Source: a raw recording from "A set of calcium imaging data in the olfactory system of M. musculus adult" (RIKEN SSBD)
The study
In vivo two-photon GCaMP imaging of the adult mouse olfactory system (sensory neuron cell bodies, their axon terminals in glomeruli, and mitral/tufted cells), comparing activity during nasal airflow and during odors at several dilutions.

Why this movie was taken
It is one trial of a series made to follow mitral/tufted cell activity, sniff cycle by sniff cycle, around an odor. The mouse is living and tracheotomized, with artificial sniffing (one cycle per 0.6 s, inferred). The cells carry GCaMP3 (brighter when calcium rises); that these are dendrites in glomeruli is inferred. Odor: acetophenone 1:100 (inferred from the file label), for 12 s. Stimulus times were not recorded; onset near 55 s is inferred from other trials, so the end would be near 67 s. Both panels show the same 417 x 24 µm strip, 0.66 µm per pixel. Top: fluorescence, gray, lightly smoothed. Bottom: dF/F against the 48-53 s mean, blurred: black no change, red +30%, yellow +80%, white +150% or more, blue -25%, cyan -50%. 267 frames, 0.105 s apart, each the mean of 3 scans, covering 48.0-75.9 s of an 81 s recording. No motion or bleaching correction, so movement can mimic signal.

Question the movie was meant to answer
Does fluorescence in this strip change around the odor period or with the sniff cycle, and if so where, when and in which direction?

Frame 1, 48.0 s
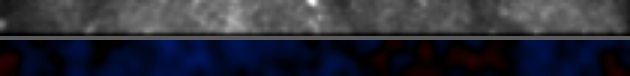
Mitral and tufted cells, the output neurons of the olfactory bulb, are at rest here, before the inferred odor onset. Each principal cell normally sends one apical dendrite into a glomerulus, where its tuft receives glutamate from the axons of sensory neurons that share one odorant receptor. Periglomerular and short-axon cells shape that input, so an odor can excite some glomeruli and suppress others. GCaMP3 reports the calcium that enters with spikes and synaptic drive, though it lags and smooths them.

The strip holds broad patches of mottled, diffuse fluorescence with dimmer gaps between them, as expected if tangled dendritic tufts fill neighbouring glomeruli. The few compact bright spots could be cell bodies or thick dendrites.

Calcium is close to its pre-odor mean: much of the strip sits slightly below it, and a few small patches slightly above. One frame cannot say whether this is sniff phase, spontaneous activity, noise or slight tissue movement. Artificial sniffing draws air through the nose every 0.6 s or so, and in other work airflow alone can drive sensory neurons mechanically. The trial asks whether acetophenone adds to, suppresses or re-times that rhythm, glomerulus by glomerulus.

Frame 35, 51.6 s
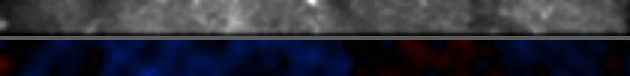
The tufts in the broad left stretch are already cycling with the artificial sniff, before any odor. Their calcium crests about 5-12% above its mean at 48.2, 48.8, 49.5, 50.0, 50.6 and 51.3 s and sinks about 4-8% below it in between, so six cycles fit the 0.6 s airflow period. Respiration-locked activity in the bulb is known without odor and is attributed mainly to olfactory sensory neurons that sense air pressure (PMC8007577), so airflow is the likely drive here.

The rhythm belongs to some glomeruli and not others. The leftmost tufts follow it weakly, with slower swings of their own that reach about +13% at 51.3 s. The glomerulus right of the bright spot stays within about 3% of its mean, and the far-right glomerulus drifts near or slightly below its own mean without a sniff beat. Different receptor neurons differ in how strongly airflow excites them, which could set this pattern.

The rhythm stops at the edge of the stretch while neighbouring texture holds still, so whole-field movement does not explain it; a local focus change cannot be excluded.

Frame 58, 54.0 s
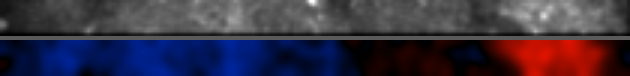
The far-right glomerulus's tufts have become active, with calcium climbing over about 2.4 s from slightly below their mean to about 20-25% above it, while neighbouring tufts show no sustained rise. The climb comes in steps: near +5% from 51.8 s, about +20% at 53.1 s, back to +11% at 53.6 s, then +23% at 54.0 s. Shared receptor input would explain why one territory brightens together, and its texture stays in place.

These swings do not keep the 0.6 s sniff beat and they precede the inferred 55 s odor onset. In repeat trials the same glomerulus also waxes and wanes before odor, but at other moments, so this is probably spontaneous activity rather than an early odor response.

The broad left stretch keeps its airflow-like cycle, with troughs at 52.2, 52.7, 53.4 and 54.0 s. From about 52 to 52.7 s its crests barely reach the mean, so the drive per sniff varies somewhat from cycle to cycle.

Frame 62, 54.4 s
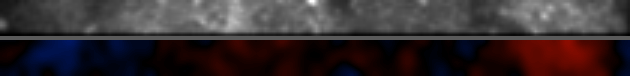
The tufts in the broad left stretch swing from trough to crest within a fraction of one sniff cycle. Their calcium is about 10% below its mean at 54.0 s, passes through the mean by 54.1-54.2 s, sits about 7% above at 54.3 s and is already slipping back at 54.4 s. Airflow arriving with each inhalation is the likely drive. The leftmost tufts recover less and stay slightly below their mean, so the modulation is uneven.

The far-right glomerulus is not on this beat. It holds about +20% while the left stretch rises, then weakens to about +12% by 54.4 s, as its own activity begins to fade. Its tufts may receive different receptor input, or local inhibition may shape them. The patch between them barely changes.

Fine texture stays in place and only some territories take part, which argues against uniform movement, although a small local focus change remains possible.

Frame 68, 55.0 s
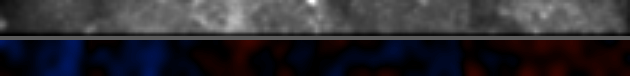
The broad left stretch of tufts completes another sniff cycle. Calcium falls about 6% below its mean at 54.5-54.6 s, passes back through it at 54.7 s, crests about 7% above it at 54.8-54.9 s and returns to it by 55.0 s. Trough and crest each come about 0.6 s after the previous ones, like the cycles since 48 s. The leftmost tufts again stay near or slightly below their mean.

The far-right glomerulus's spontaneous event dies away. Having nearly halved by 54.4 s, its calcium holds near +12-14% until 54.7 s, drops to about +8% at 54.8 s and is only about 3% above its mean by 55.0 s. The loss is spread over about 0.7 s, which GCaMP3 can follow. It last falls while the left stretch crests, but this glomerulus shows no steady sniff beat, so that coincidence is weak evidence for lateral inhibition.

No clear acetophenone response has appeared.

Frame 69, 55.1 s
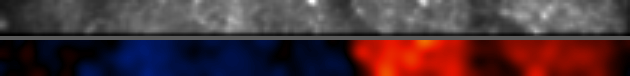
The glomerulus between the bright spot and the far-right territory, nearly flat until now, switches on abruptly. Its tufts go from slightly below their mean to about +30% within one 0.1 s frame, with small spots higher. This is probably the first acetophenone response: it falls at the inferred onset, and repeat trials show the same glomerulus switching on between 55.1 and 55.6 s. Synchronous glutamate release from sensory axons sharing a receptor could depolarize the whole tuft together. Calcium rises across roughly 70-80 µm with sharp borders, matching the median glomerular diameter of about 78 µm (PMC12686850).

The far-right glomerulus rises again to about +18%, no higher than before, so this could still be its own activity rather than odor drive. Meanwhile the broad left stretch is in its sniff trough, about 0.6 s after the last, so its dip need not be odor-evoked inhibition. The odor response therefore starts about 0.3 s before that stretch's next expected crest, as if it waited for the next inhalation.

The neighbouring territories do not jump with it and the texture holds its place, arguing against movement.

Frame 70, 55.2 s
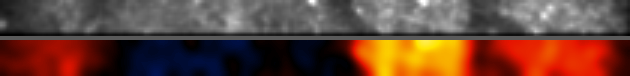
Acetophenone drive is probably now recruiting several glomeruli at different latencies. The tufts of the glomerulus right of the bright spot keep loading calcium, roughly doubling from about +30% to about +65% in 0.1 s within the same sharp borders. A second consecutive rise fits continuing glutamate release plus dendritic spiking, smoothed by GCaMP3.

The leftmost tufts, until now mostly at or below their mean, jump to about +20% across roughly 50 µm, one frame later than that glomerulus. Their sensory axons may carry a less sensitive receptor, or inhibition may delay their firing. The far-right glomerulus climbs to about +35-40%, well above its pre-odor peak, so odor is probably now adding to its own activity.

The broad left stretch between them stays slightly below its mean, though less so than at 55.1 s, as its sniff rhythm would predict; suppression is not needed. Such opposite, territory-bound changes argue against whole-field movement.

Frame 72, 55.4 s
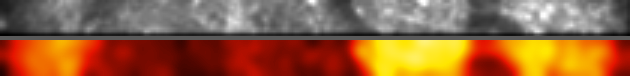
Acetophenone has now probably engaged three glomeruli, each loading calcium on its own schedule. The glomerulus right of the bright spot rises to about +80%, up to +95% in places, but most of that gain comes by 55.3 s. Its tufts may be nearing the peak of this sniff's receptor input, with periglomerular inhibition possibly limiting further drive. The far-right glomerulus accelerates instead, to about +47% at 55.3 s and +65-75% at 55.4 s. That is well over double its pre-odor peak, so spontaneous activity alone no longer explains it. The leftmost tufts climb more steadily, to about +50-60%.

The broad left stretch recovers from its trough to about +15%, on time for its sniff-linked crest. This crest is about twice the last two, so acetophenone probably adds a weak phasic excitation here too, or out-of-focus dendrites contribute. The unequal, territory-bound gains in unmoved texture point mainly to calcium.

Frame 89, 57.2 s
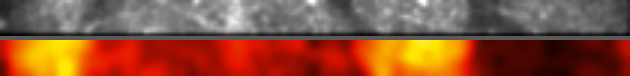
Acetophenone drive separates the glomeruli into brief and lasting responders, and each sniff is now visible in the odor response. The far-right glomerulus's tufts peak near +95-100% at 55.7 s, halve by 56.1 s and fall to about +8% by 57.2 s. If odor lasts to about 67 s, this is a transient response during continued stimulation. Receptor adaptation, presynaptic inhibition of the sensory terminals or lateral inhibition could cut its drive.

The glomerulus right of the bright spot pulses rather than holding steady. Its calcium crests near +81% at 55.5 s, +96% at 56.0 s, +91% at 56.5 s and +78% at 57.0 s, with troughs of about +50-60% between, so the response is already declining after the second sniff.

The leftmost tufts stay active and crest near +60-67% at 55.6, 56.1, 56.7 and 57.2 s, in step with the broad left stretch. The middle glomerulus first crests with them, then leads by up to 0.2-0.3 s. The broad stretch's troughs climb from about the mean to about +12%, so weak excitation accumulates there. Fixed texture and these diverging changes argue against a shared movement.

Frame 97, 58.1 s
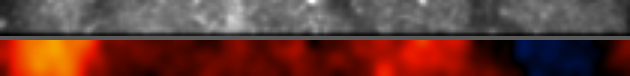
The far-right glomerulus has finished its acetophenone response while the other two stay elevated. Its tufts settle at about their mean by 57.5 s and about -4% at 58.1 s. That is no lower than their quiet level at 50-51.5 s, before their spontaneous event, so excitation has ended but active suppression is not shown. Receptor adaptation or presynaptic inhibition of the sensory terminals could explain the loss. In other mice, prolonged odor weakens glomerular responses mainly through adaptation of the sensory neurons (PMC4585128).

The glomerulus right of the bright spot delivers another pulse: its calcium dips to about +34%, crests near +61% at 57.7 s, then falls to about +24% by 58.1 s. The leftmost tufts and broad left stretch crest at 57.9-58.0 s, so the middle glomerulus leads them by about 0.2-0.25 s, over a third of a cycle. Such a fixed offset fits different sniff-phase locking, perhaps set by receptor kinetics and local inhibition, and argues against uniform movement.

The leftmost tufts remain strongly active, between about +40% and +64%. The broad stretch's trough is back to about +5-8%, so its accumulation is not continuing.

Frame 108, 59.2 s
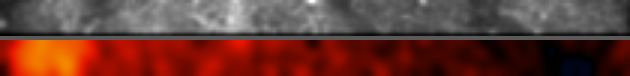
The glomerulus right of the bright central spot is losing its acetophenone response sniff by sniff. Its tufts still pulse, but successive crests shrink from about +61% at 57.7 s to +47% at 58.3 s and +35% at 58.8 s, and calcium falls to about +10% by 59.2 s. Each crest is about three quarters of the one before. Receptor adaptation or presynaptic inhibition of sensory terminals could weaken each sniff's glutamate release; growing local inhibition is another possibility.

The leftmost tufts keep responding, swinging between about +33% and +58%. They crest with the broad left stretch at 58.5 and 59.1 s, while the fading glomerulus crests 0.2-0.3 s ahead of them, so the offset in sniff timing recurs over two more cycles. The broad stretch reaches about +22% yet falls to about +3% at 58.8 s, suggesting strongly phasic drive.

The far-right glomerulus stays within a few percent of its mean, at its quiet level and without a beat. A sniff-locked focus shift would not give neighbours different phases or spare one of them, so most of this pulsing is probably calcium.

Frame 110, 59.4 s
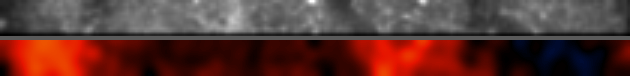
The glomerulus right of the bright central spot fires another sniff-locked pulse, so its acetophenone response has weakened but not ended. Its tufts climb from about +10% to +25% in 0.2 s, about 0.6 s after the 58.8 s crest of +35%. The crest is again roughly three quarters of the last, so adaptation or presynaptic inhibition is still eroding the drive per sniff.

The rise begins in compact spots in the half nearer the central spot, already near +20% at 59.3 s, then fills the surrounding neuropil, reaching about +30% in that half and less than +20% farther away. These spots may be thick dendrites or cell bodies with faster calcium entry, and the uneven fill suggests that some cells in the glomerulus keep responding longer than others.

Meanwhile the leftmost tufts fall from about +48% to +36%, and the broad left stretch from about +18% to +7%, keeping the same offset in sniff timing. The far-right glomerulus stays about 2% below its mean, at its quiet level.

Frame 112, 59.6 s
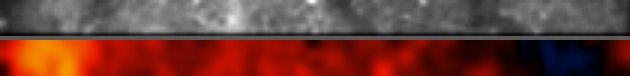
The sniff cycle has passed activity from the middle glomerulus to the left-hand tufts. The leftmost tufts reload calcium from about +36% to +50%, and the broad left stretch climbs from about +7% to +19%, roughly 0.6 s after their 59.1 s crests. The leftmost crest is a little lower than the last but within the range of recent ones, so their acetophenone drive is holding up far better than that near the central spot.

The glomerulus right of that spot ends its pulse. Its mean falls from about +25% to +19% at 59.5 s and +15% at 59.6 s, with one compact spot lingering near +25%, perhaps a thick dendrite or cell body that clears calcium more slowly. This fall is gradual enough for GCaMP3, whose signal decays over about 0.2 s in beating heart cells (PMC4630588), so no movement need be invoked.

The broad stretch rises together over some 160 µm, about twice the median glomerular diameter of 78 µm (PMC12686850), so it probably holds more than one weakly driven, airflow-sensitive glomerulus. The far-right glomerulus stays near its quiet level, about -2%, regardless.

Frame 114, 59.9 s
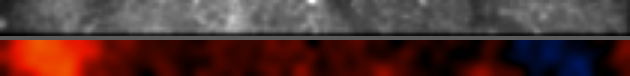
The tufts are running down between sniffs, and the leftmost glomerulus is the only one that keeps a substantial acetophenone response through the trough. Its calcium falls from about +50% to +37%, so successive sniffs probably arrive before GCaMP3 and dendritic calcium can recover, or firing continues between them. The broad left stretch drops from about +19% to +7%, about 0.6 s after its last fall, so its weak drive is almost entirely phasic.

One bright structure within that stretch holds near +20% until 59.8 s, then falls to about +7% in the next frame. It swings more than its surroundings on each cycle, so it may be a thick dendrite or cell body with a larger airflow-linked signal, although a small focus change could exaggerate the drop.

The glomerulus right of the central spot sinks to about +5%, as it did just before its last pulse. It falls alongside the left tufts here because it leads them by only about a third of a cycle, not half. The far-right glomerulus stays near -4%, still at its quiet level.

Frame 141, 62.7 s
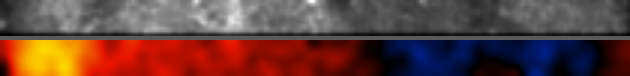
The glomerulus right of the central spot spends the last of its acetophenone response, then sinks slightly below its pre-odor level. Its sniff pulses keep shrinking, to about +16% at 60.1 s, +7% at 60.6 s and +2% at 61.2 s, and calcium settles near -5 to -6% by 62.2-62.7 s. Before odor this glomerulus stayed within about 3% of its mean, and repeat trials show the same late dip, so the small deficit is probably real. In other work, suppressed calcium in mitral and tufted cells nearly always came with reduced glutamate input (PMC8059884), so lost sensory drive is as plausible as local inhibition; bleaching could contribute. The far-right glomerulus also rests near -5%, no lower than its quiet level before odor.

The leftmost tufts keep pulsing about every 0.6 s. Their crests sag from about +59% at 60.2 s to +45% at 61.5 s, then recover to +62-65% at 62.1 and 62.7 s, so their drive fluctuates slowly without failing. The broad stretch cycles with them between about the mean and +20-25%.

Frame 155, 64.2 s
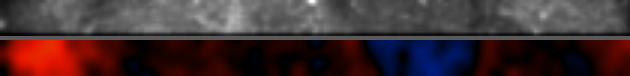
The leftmost tufts remain the strongest acetophenone responders, but their drive is waning. Their sniff crests fall from about +65% at 62.7 s to +53% at 63.2 s and +45% at 63.9 s, and their low points from about +33% to +25%, perhaps through adaptation of their sensory neurons. The broad left stretch keeps its 0.6 s rhythm with little loss, reaching about +18% at 63.2 and 63.9 s and returning almost to its mean at 63.6 and 64.2 s.

The far-right glomerulus shows only a brief event. Its tufts stay near -5 to -7% through 63.8 s, jump to about +7% at 64.0 s and are back near +1% by 64.2 s. A flicker of some 0.3 s fits a short burst of spontaneous activity in a glomerulus that also fluctuated before odor; it does not show lasting release from inhibition. The glomerulus right of the central spot does not join in and stays near -6%, so the burst is local.

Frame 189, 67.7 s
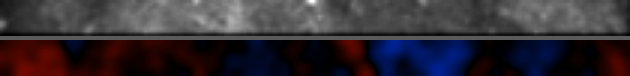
Acetophenone drive to the leftmost tufts probably ends here. They keep pulsing with each sniff, with crests of about +47% at 64.5 s, +40% at 65.1 s, +32% at 65.7 s, +37% at 66.3 s and +35% at 67.0 s. The next sniff brings no clear crest: calcium slides from about +30% at 67.1 s to +22% at 67.5 s and +7% at 67.7 s. The broad left stretch loses its added excitation at the same time, its crest falling from about +22% at 66.9 s to +14% at 67.4 s. Two territories weakening on the same sniff, near the inferred 67 s end, fit odor removal better than adaptation. Repeat trials end at about the same time.

The glomerulus right of the central spot stays near -5 to -8%, with no rebound; lost sensory drive, local inhibition or some bleaching could keep it there.

The far-right glomerulus wavers between about -5% at 64.8 s and +4% at 66.6 s, without a sniff beat, as in its quiet periods before odor.

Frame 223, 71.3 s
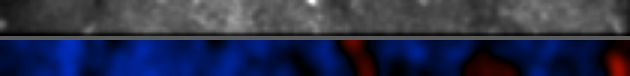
The leftmost tufts have lost their acetophenone response, which supports odor removal near the inferred 67 s end. Their calcium falls through its pre-odor mean at 67.9-68.3 s and settles near -8 to -11% by 69-71 s, lowest along the border facing the broad stretch. Their weak pre-odor sniff swing is also reduced. A tuft that answered each sniff for 12 s now barely follows airflow, in this and repeat trials, so its sensory neurons may still be adapted; post-odor inhibition would look similar.

The broad left stretch keeps cycling at 0.6 s, with crests at 68.1, 68.7, 69.3, 69.8, 70.5 and 71.1 s and troughs near -7 to -11%. The added excitation has gone, but airflow probably still drives it.

The glomerulus right of the central spot remains near -5 to -8%. The far-right glomerulus rises from about -6% to its mean at 70.2-70.8 s, then slips again. A narrow oblique band beside the central spot and the far-right outer edge stay slightly raised, as they have since the odor response. Repeat trials show both in the same places, so they are a consistent after-effect of odor whose source, tissue displacement or other cells, is unknown.

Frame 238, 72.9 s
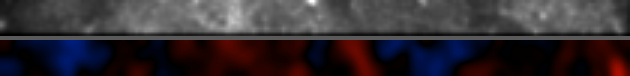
The airflow-linked rhythm persists in the broad left stretch after acetophenone has gone. Its tufts sink to about -10% at 71.3 s, crest at about +3% at 71.6 s, +1% at 72.3 s and +3% at 72.9 s, and return to about -7 to -9% in the troughs at 72.0 and 72.7 s. The 0.6 s spacing matches the inferred sniff cycle and the swing is nearly as large as before odor, around a slightly lower mean. The airflow drive therefore survived 12 s of odor in these tufts, with a little less ongoing calcium.

The leftmost tufts wander between about -11% and -1% without a clear sniff beat, so neither their odor drive nor their weak airflow drive has returned. The glomerulus right of the central spot stays near -3 to -5%, without a pulse but edging upward. The far-right glomerulus rises briefly to about +4% at 72.8 s, within its usual fluctuations.

The oblique band and outer edge remain slightly raised and steady, unlike the cycling tufts beside them.

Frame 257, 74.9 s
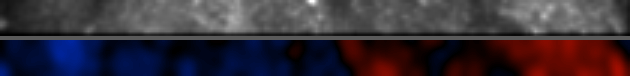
The far-right glomerulus has probably begun another spontaneous event. Its tufts lie about 4% below their mean at 73.2 s, turn mildly positive from 73.9 s, then climb to about +11% at 74.8 s and +13% at 74.9 s across the territory, resembling but not matching the rise before odor. No new odor is needed.

The glomerulus right of the central spot, slightly low since about 62 s, creeps back to its mean by 74 s and brightens to about +7% in its nearer half at 74.9 s. Such a gradual recovery makes bleaching a poor sole explanation for its long deficit, and repeat trials show it returning at about the same time, so the sensory drive or inhibition behind the deficit probably takes some 7 s after odor to reset.

The broad left stretch crests at 73.5, 74.1 and 74.7 s between troughs at 73.2, 73.8 and 74.4 s, extending the airflow rhythm. It is slightly below its mean at 74.9 s while the other two brighten, which argues against a uniform brightness change. The leftmost tufts stay near -10%, without renewed drive; lasting adaptation, inhibition or tissue displacement could hold them there.

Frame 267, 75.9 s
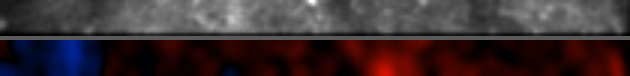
The far-right glomerulus completes a discrete calcium event without odor. Its tufts peak near +17% at 75.0-75.1 s, stay around +11-14% through 75.6 s, then fall to about +5% by 75.7 s. Like the pre-odor rise it keeps no sniff beat and is probably spontaneous.

The glomerulus right of the central spot keeps its rise and adds to it, from about +4% to +10% overall and +14% in its nearer half by 75.9 s, with one fixed spot higher. Repeat trials also carry it above its pre-odor mean at this time, so its sensory drive or excitability has probably recovered and slightly overshot.

The broad left stretch still cycles, with crests at 75.3 and 75.8 s and troughs at 75.0 and 75.6 s, so its sniff-like rhythm outlasts the odor. The leftmost tufts, the longest responders, stay about 5-10% low, deepest along their inner border. Lasting adaptation, post-odor inhibition or slight displacement could explain that.

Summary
Mitral and tufted cells receive odor input in glomeruli, where sensory axons excite their dendritic tufts and local interneurons shape the result. Before the inferred 55 s onset, the broad left stretch cycled every 0.6 s from the first frames, probably with airflow. The far-right glomerulus was intermittently active off that beat (about +23% at 54.0 s).

At 55.1 s the glomerulus right of the bright central spot switched on, followed within 0.1 s by the leftmost tufts and the far-right glomerulus, probably driven by acetophenone. The far-right response peaked near 55.7 s and was over by 57.5 s. The middle glomerulus pulsed with each sniff, its crests shrinking from about +96% at 56.0 s to +2% at 61.2 s, then rested near -6%. The leftmost tufts pulsed until about 67 s, then settled near -10%. The broad stretch gained weak excitation until about 67.4 s and kept its rhythm afterwards. Adaptation of sensory neurons, presynaptic inhibition or local inhibition could explain these different courses. By 75.9 s the middle glomerulus had recovered, while the leftmost tufts stayed low.

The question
Largely answered. Fluorescence rises in three territories at 55.1-55.2 s, and three repeat trials show the same territories, with similar durations, within about 0.4 s of that time. The response lasts about 2 s far right, 6 s in the middle and 12 s leftmost. The broad stretch also rises modestly, by about 10%.

Fluorescence also follows the sniff period. The broad stretch cycles at 0.60 s before, during and after odor, so odor is not required. The leftmost and middle glomeruli pulse at the same period during odor. The far-right glomerulus shows no clear beat.

Sideways shifts were about 0.3 µm or less, and the rhythm stops at territory borders, so movement alone is an unlikely source; a local focus change is not excluded. Stimulus and sniff times were not recorded and there is no blank trial, so acetophenone causation and true sniff locking remain inferred, and inhibition is unproven.

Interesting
1. The longest responder loses its airflow drive. The leftmost tufts' sniff-period swing falls from about 3% before odor to 1% after it, here and in all three repeats, while the broad stretch keeps most of its swing. Adapted sensory neurons could explain this; in other work prolonged odor weakens glomerular responses mainly through the sensory neurons (PMC4585128). Confidence is moderate for the loss and low for the cause. Blank trials, and imaging of sensory terminals, would test it.

2. The middle glomerulus falls below baseline during odor and recovers above it near 75 s, in every trial. This argues against bleaching alone. The far-right glomerulus only returns to its quiet level in this trial. In other work, suppressed calcium usually accompanied reduced glutamate input (PMC8059884), so confidence is moderate for the deficit and low for local inhibition. Imaging glutamate and calcium together, with GABA receptor block, would separate them.

3. Glomeruli pulse at different sniff phases. From about 57 s the middle glomerulus crests about 0.2 s, a third of a cycle, before the left tufts, and repeats agree. This could reflect receptor kinetics, concentration or local circuits. Confidence is high for the offset and low for its cause. Recorded airflow, varied sniff rate and several dilutions would show what sets the lead.

